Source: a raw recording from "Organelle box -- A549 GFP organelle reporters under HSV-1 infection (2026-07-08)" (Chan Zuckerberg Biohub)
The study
Live A549 human lung adenocarcinoma cells, each well carrying one GFP-tagged organelle marker, were left uninfected or infected with mCherry-tagged herpes simplex virus 1 at MOI 3 and filmed on a spinning-disk confocal. For this marker the collection has 18 uninfected and 32 infected fields, so that organelles can be compared with and without virus.

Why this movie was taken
It is one uninfected control field; nobody chose it for what it shows, and it may be uneventful. Four panels show the same field. Top left: GFP-PEX3, a peroxisome marker (maximum projection that may not span the whole cell depth). Top right: label-free phase, one plane. Bottom left: the virus's mCherry channel, which reports infected cells, one plane. Bottom right: Hoechst (DNA), one plane. Seven frames, at 0, 3, 6, 9, 12, 15 and 18 h after virus was added to the infected wells; 0.351 µm per pixel. Cells can move, divide or detach unseen between frames. Contrast is fixed, with gamma 0.7 for fluorescence, and the brightest parts can saturate. Bleaching, drift and focus are uncorrected.

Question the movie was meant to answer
Without virus, do peroxisome distribution and brightness, cell shape and number, nuclei or the mCherry channel change over 18 h, and if so how?

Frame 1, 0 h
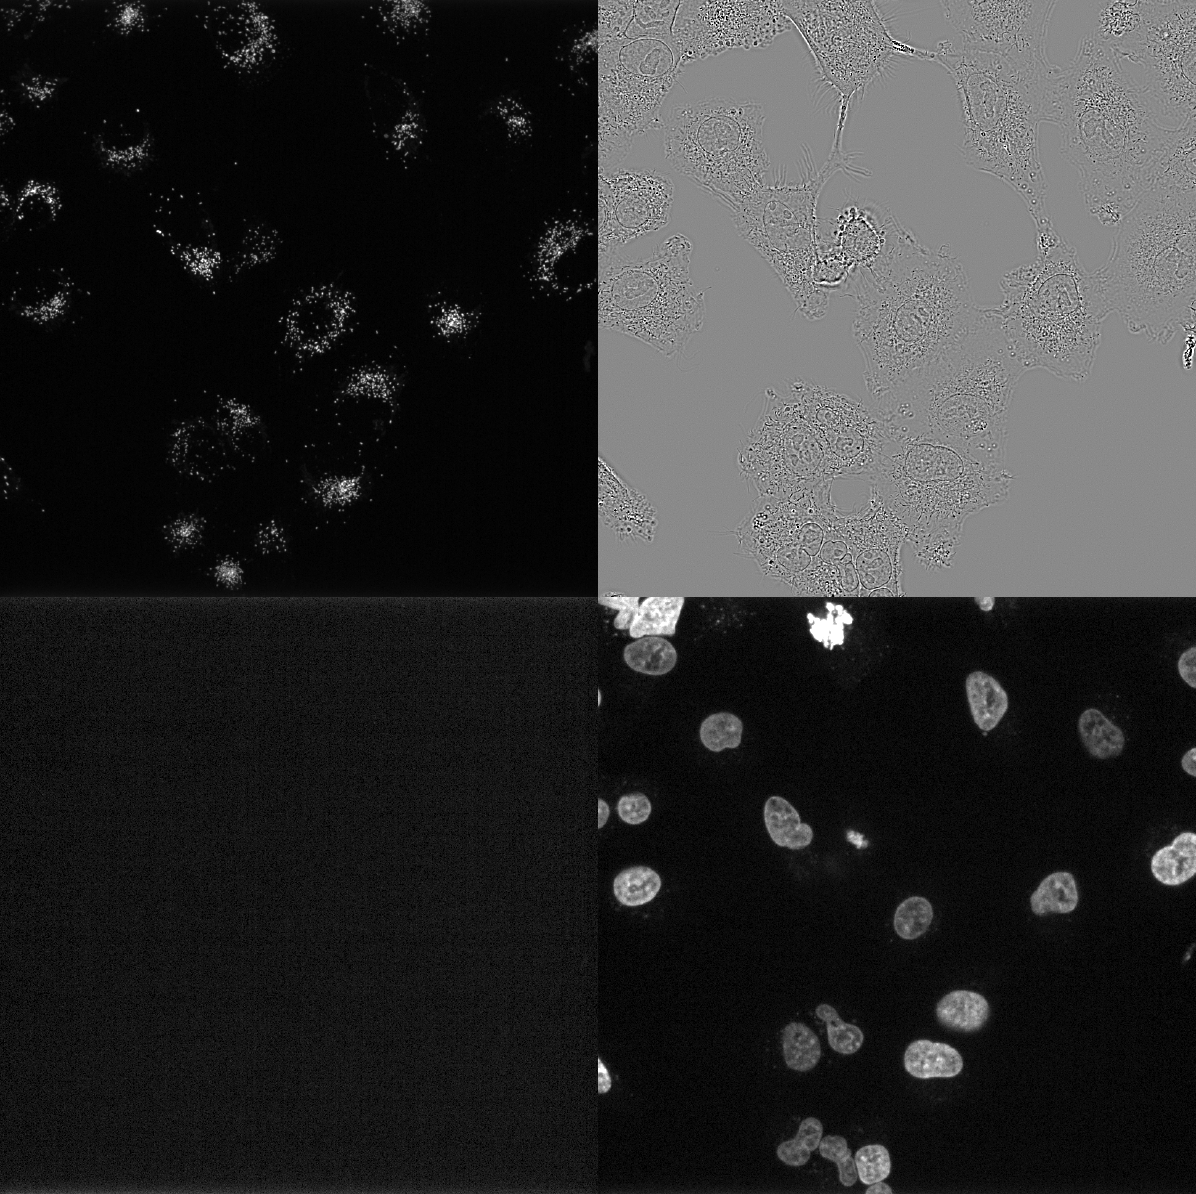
These A549 lung adenocarcinoma cells carry GFP-PEX3, a peroxisomal membrane protein that helps import other membrane proteins. The tagged organelles oxidise very-long-chain fatty acids and handle hydrogen peroxide; in mammalian cells they move along microtubules and multiply by growth and fission. This uninfected field tests what peroxisomes, cells and nuclei do over 18 h without HSV-1, so that changes in infected wells can be judged against it.

At the start the cells are mostly healthy, well spread and subconfluent, touching in small groups with open substrate between them. Their peroxisomes are discrete puncta, gathered beside the nucleus in many cells and ringing it in others, probably reflecting microtubule organisation around the centrosome. Brightness differs between cells, perhaps through unequal GFP-PEX3 expression. Most nuclei are in interphase, with textured chromatin, but several are lobed or dumbbell-shaped, an irregularity common in cancer lines.

Two places show probable division. A cell near the upper edge holds a very bright, ragged chromatin mass and bears fine fibres at its margin, so it is probably in early mitosis, although abnormal condensation is possible. Near the centre lie two adjoining rounded bodies with beaded margins: one holds a small compact chromatin bar and scattered peroxisomes, while beside it there is only a blurred DNA haze, as if the second chromatin set lay outside the plane. That fits telophase, though a dying cell cannot be excluded from one frame. The mCherry channel shows only background, as expected without virus.

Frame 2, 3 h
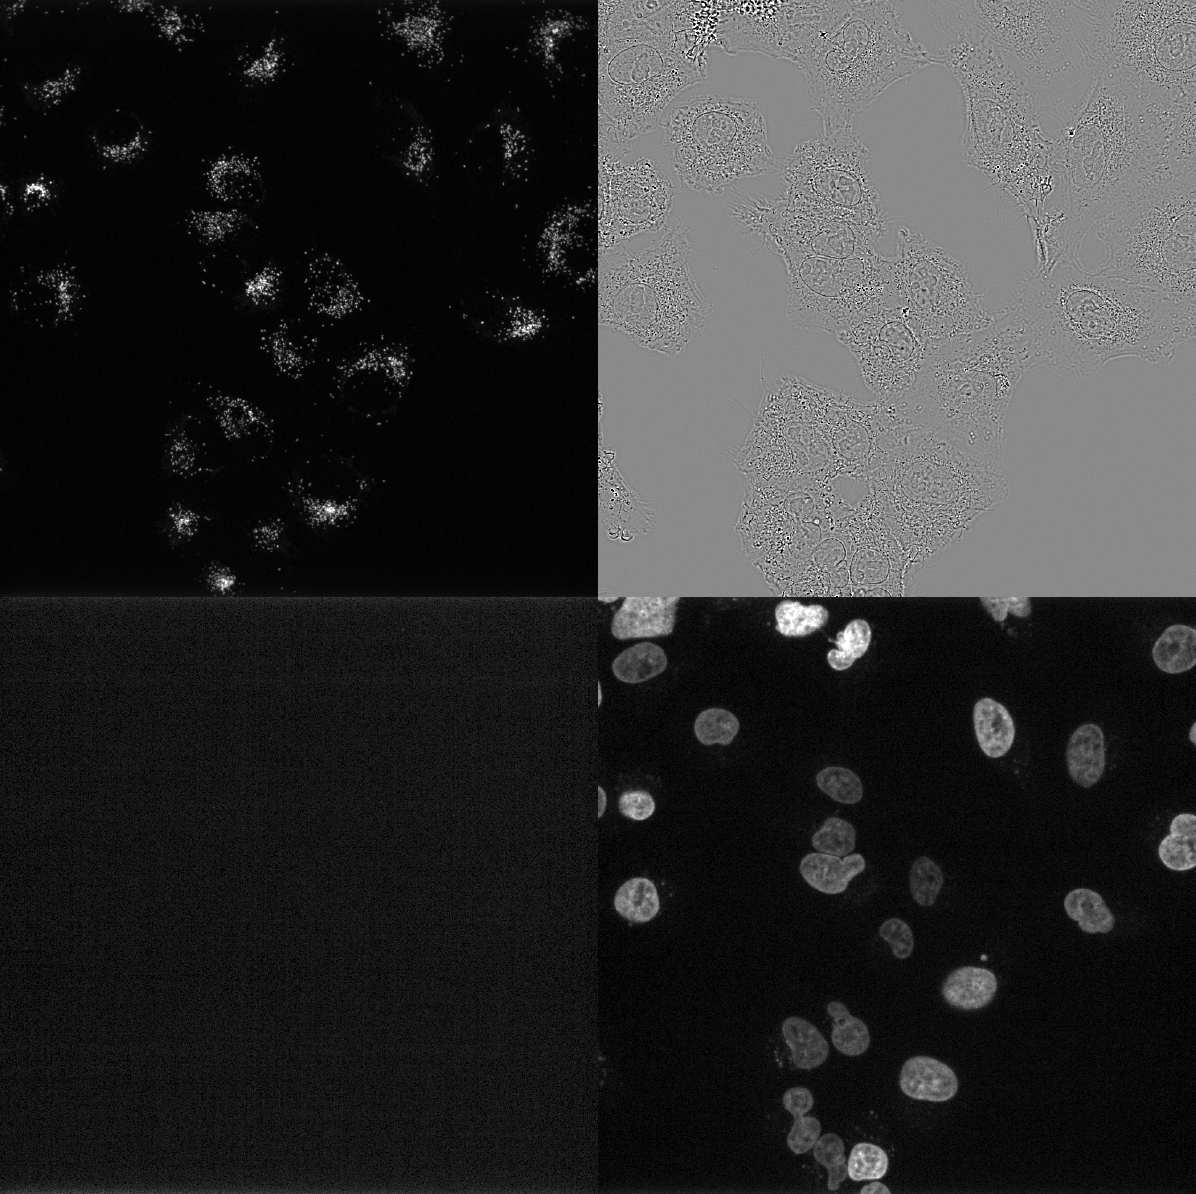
The cells have kept cycling: the upper-edge cell completed mitosis, as its condensed chromatin gave way to two bright daughter nuclei. A thin DNA thread still seems to link them and one is lobed, suggesting a chromatin bridge from imperfect segregation, a likely source of misshapen nuclei in cancer lines. Peroxisome clusters lie beside both nuclei, so each daughter probably inherited part of the parent's pool.

In the centre, five interphase nuclei in flat cells now lie where there were a bilobed nucleus, an oval nucleus and the rounded pair. Two divisions account for them best. The pair has probably respread as two cells beside the bilobed nucleus, as expected after telophase. The oval nucleus has given way to two small, dim ones whose DNA signals nearly match and fit half shares of the parent's, and its broad ring of peroxisomes has become one group beside each. That cell probably passed through mitosis unseen within the 3 h. The pairings are inferred, since cells were not followed between frames.

Elsewhere cells crawl and respread, narrowing the gap in the lower group. Peroxisomes remain punctate and juxtanuclear without an obvious overall brightness change, and mCherry stays at background.

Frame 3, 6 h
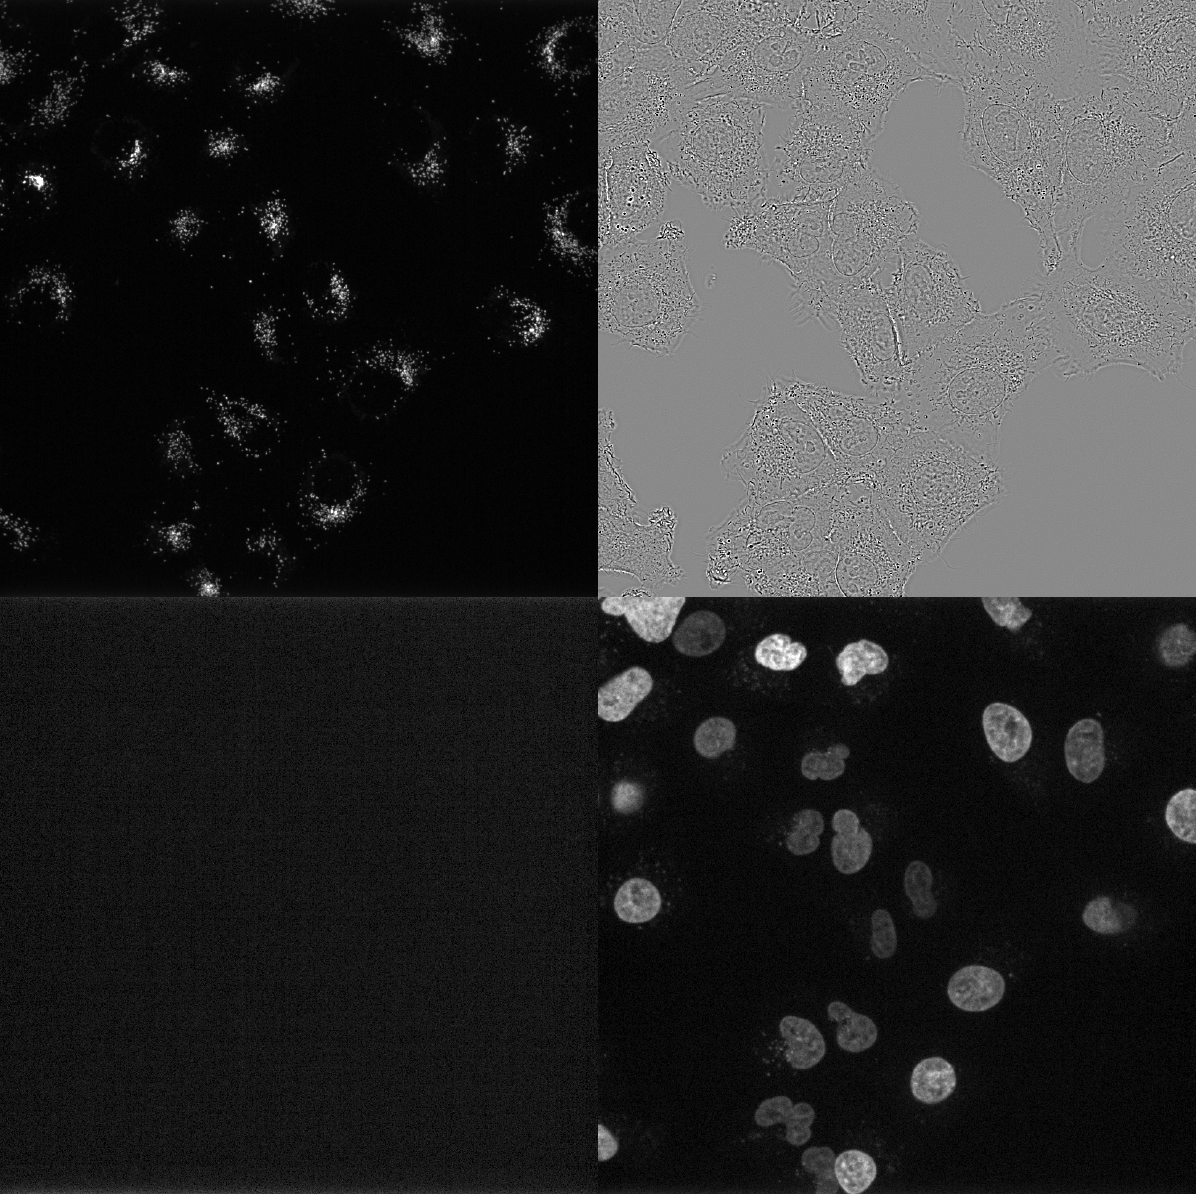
The cells spend this interval migrating and remodelling contacts, with no clear new mitosis. The lower group has closed its small central gap, the upper-left cells now meet across formerly bare substrate, and new nuclei at the left side probably belong to cells that crawled in, so a higher count here need not mean division.

The upper-edge daughters have moved apart, their nuclear centres now nearly 30 µm from each other, yet a very faint DNA thread still arches between them. The chromatin bridge therefore seems to have stretched and thinned without breaking. One nucleus stays notched and both remain bright. The five central nuclei also persist and have shifted past one another. One that was oval now bears a small bud, and another has become waisted, so lobing can arise in interphase too, perhaps as cytoskeletal forces squeeze soft nuclei. Rotation or focal plane could contribute.

Peroxisomes rearrange cell by cell: some central rings and spreads have condensed into compact juxtanuclear clusters, while a lower cell's cluster has opened around its nucleus. That fits local microtubule reorganisation during movement, not a shared response. mCherry remains at background.

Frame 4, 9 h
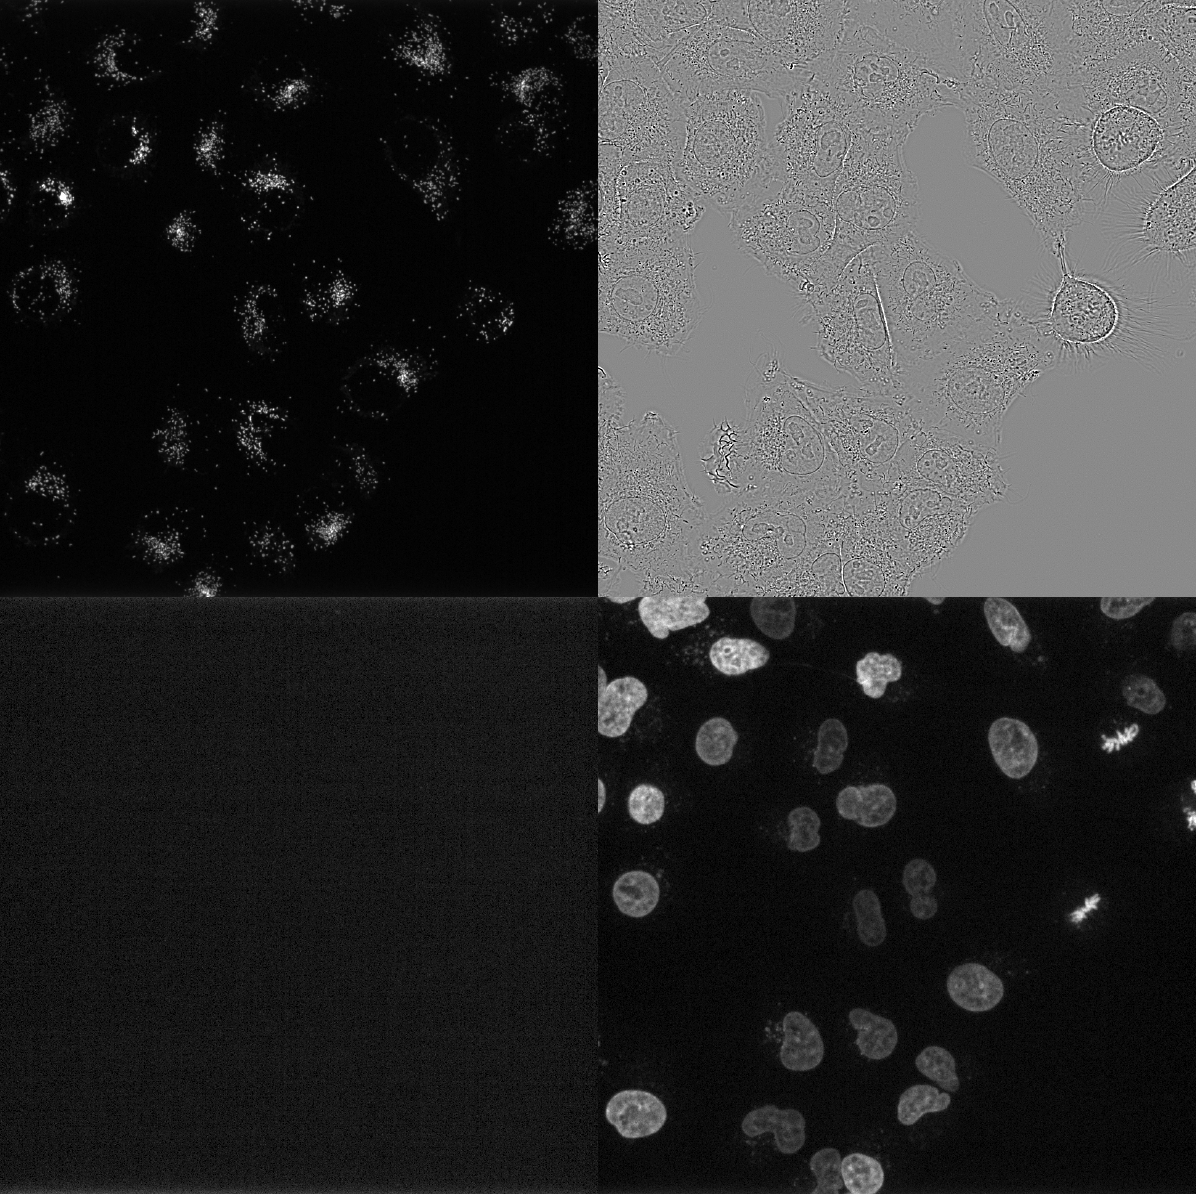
Three cells on the right have entered mitosis: they have rounded up on retraction fibres, and their chromatin has condensed. Two show clear plates near metaphase, one still ragged, while the third is cut by the field edge. Their peroxisomes have loosened from juxtanuclear clusters into scattered puncta, a change that fits the rebuilding of interphase microtubules into a spindle. In HeLa and HEK293 cells peroxisomes instead gather at the spindle poles and are shared out evenly (PMC2633614); no such polar clusters stand out here, so these cells may partition them more loosely.

A lower-right cell has probably already divided, because two smaller, dimmer nuclei in separate cells replace its single round one. One probable daughter carries about five times the PEX3 signal of the other, and together they roughly match the parent at 6 h. That suggests unequal inheritance, though depth could contribute.

The upper-edge chromatin bridge persists as a faint thread, stretched as the nuclear centres separate to about 50 µm and ending at a bright point on the lobed nucleus. Pulling on this bridge may maintain that distortion.

Among the central nuclei, one bud is no longer visible while another waist has deepened, so interphase shape keeps changing. mCherry stays at background.

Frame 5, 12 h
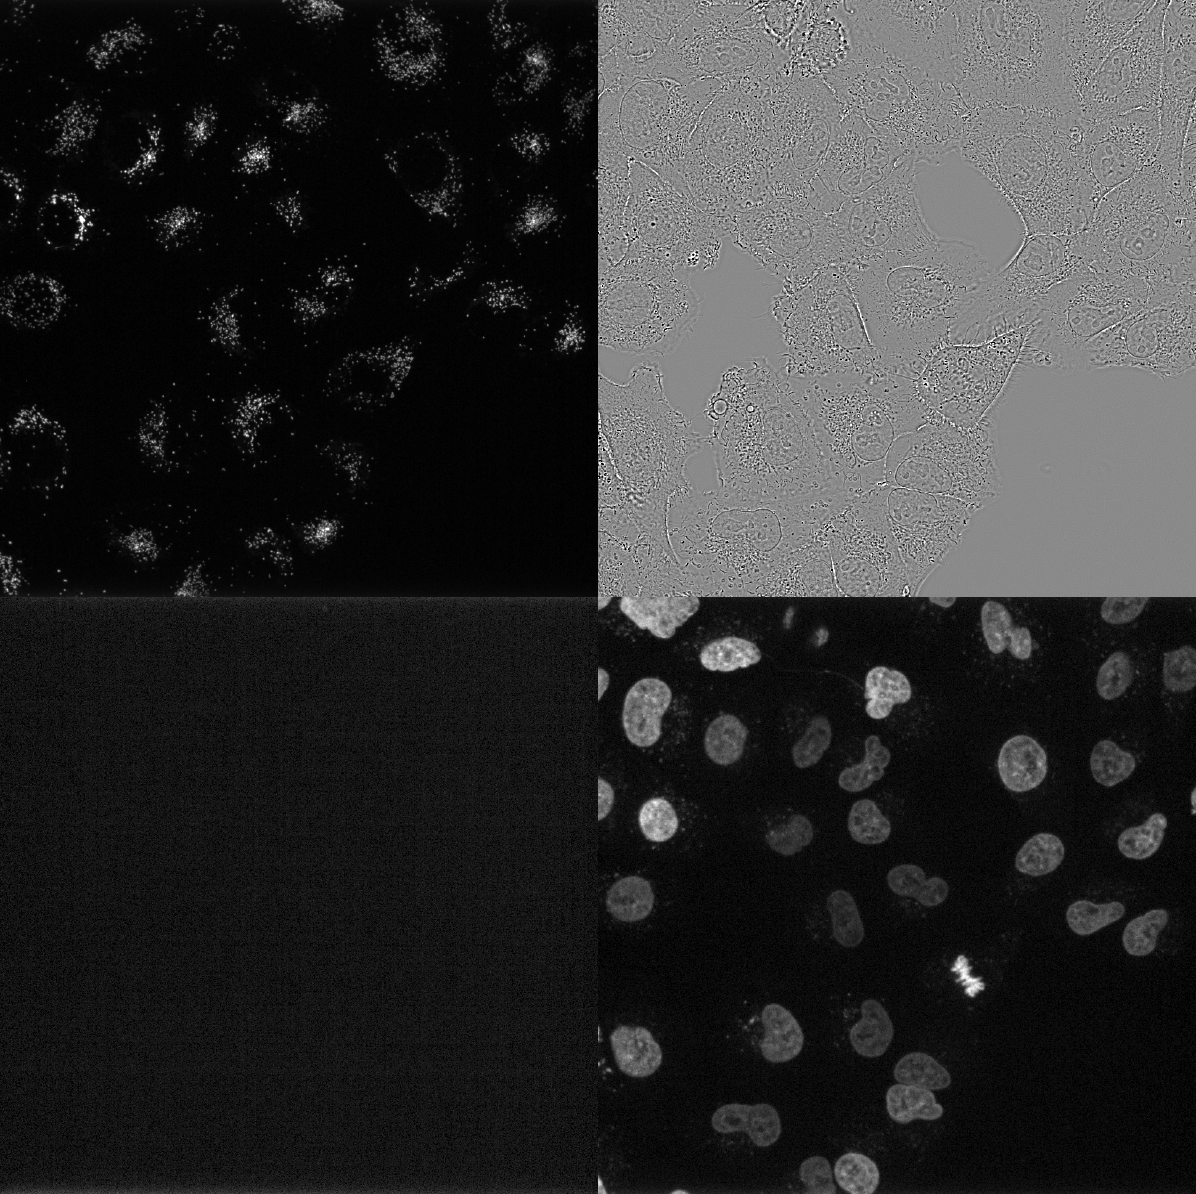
The three mitoses on the right have apparently finished: their plates are gone, and about six interphase nuclei lie where they stood, including one cut by the field edge, though exact pairings are uncertain. The daughters have respread, and most have regathered their peroxisomes beside the nucleus. This fits interphase microtubules reforming after the spindle disassembles, so the earlier scattering was reversible.

Division continues. The neighbouring right-central cell has formed a metaphase-like plate while still partly spread, and its peroxisomes remain biased to one side. At the top edge, two small compact chromatin bodies in adjoining rounded cells replace one dim nucleus, probably telophase. In the centre, the large bilobed nucleus has given way to two, each with close to half its DNA signal and its own peroxisome cluster, suggesting an unseen division; one of the two is dumbbell-shaped from the start. The deeply waisted nucleus below them remains single, with peroxisomes beside both lobes, so a waist need not lead to division.

The upper-edge chromatin bridge persists, longer still, with the nuclear centres about 56 µm apart. Spreading cells have enclosed the upper gap, and mCherry stays at background, so uninfected cells are still proliferating toward confluence.

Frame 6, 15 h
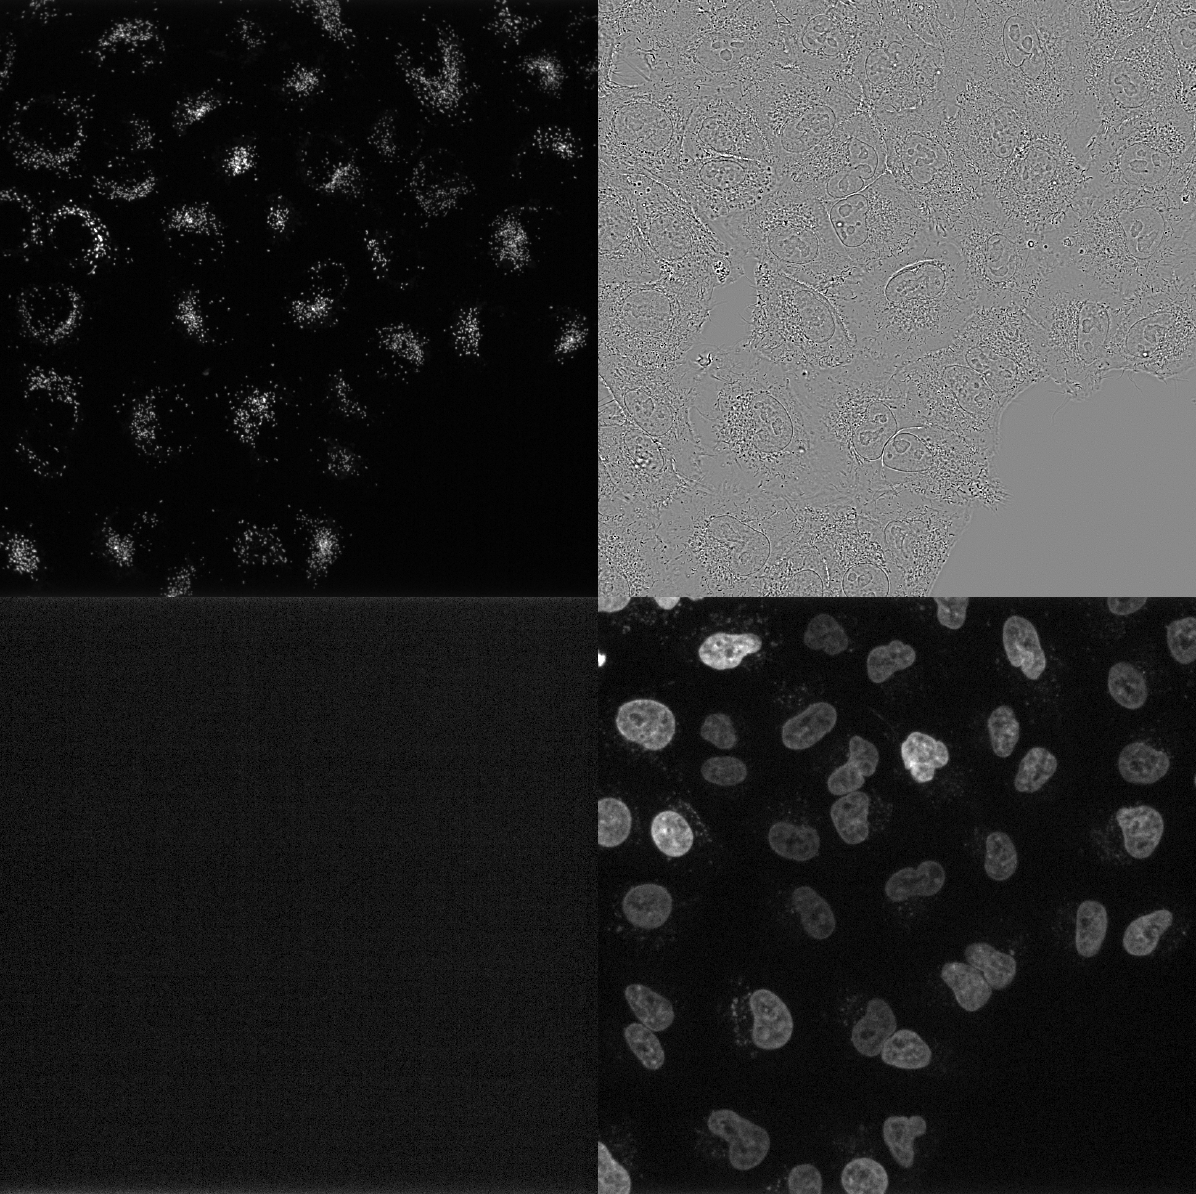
The cells are dividing in a burst that fills the remaining space. The right-central metaphase cell has completed mitosis, leaving two adjoining interphase nuclei. The daughters' peroxisome clusters look unequal, consistent with the one-sided distribution at metaphase, though depth could contribute. The top-edge chromatin bodies have become two separated interphase nuclei, supporting telophase.

Three more divisions probably fell between frames: pairs of smaller nuclei replace single nuclei at the upper left, lower left and upper right. The lower-left pair has peroxisomes to either side, probably a split parental pool. A compact, very bright chromatin mass at the left edge may be another mitosis.

Only a short thread remains visible beside the lobed upper-edge nucleus, as that daughter has moved farther away; the bridge has probably snapped, unless the rest lies out of focus.

Spreading cells have closed the upper gap and narrowed the left one, while the lower-right substrate stays bare. Peroxisomes remain punctate and mostly juxtanuclear, and mCherry stays at background.

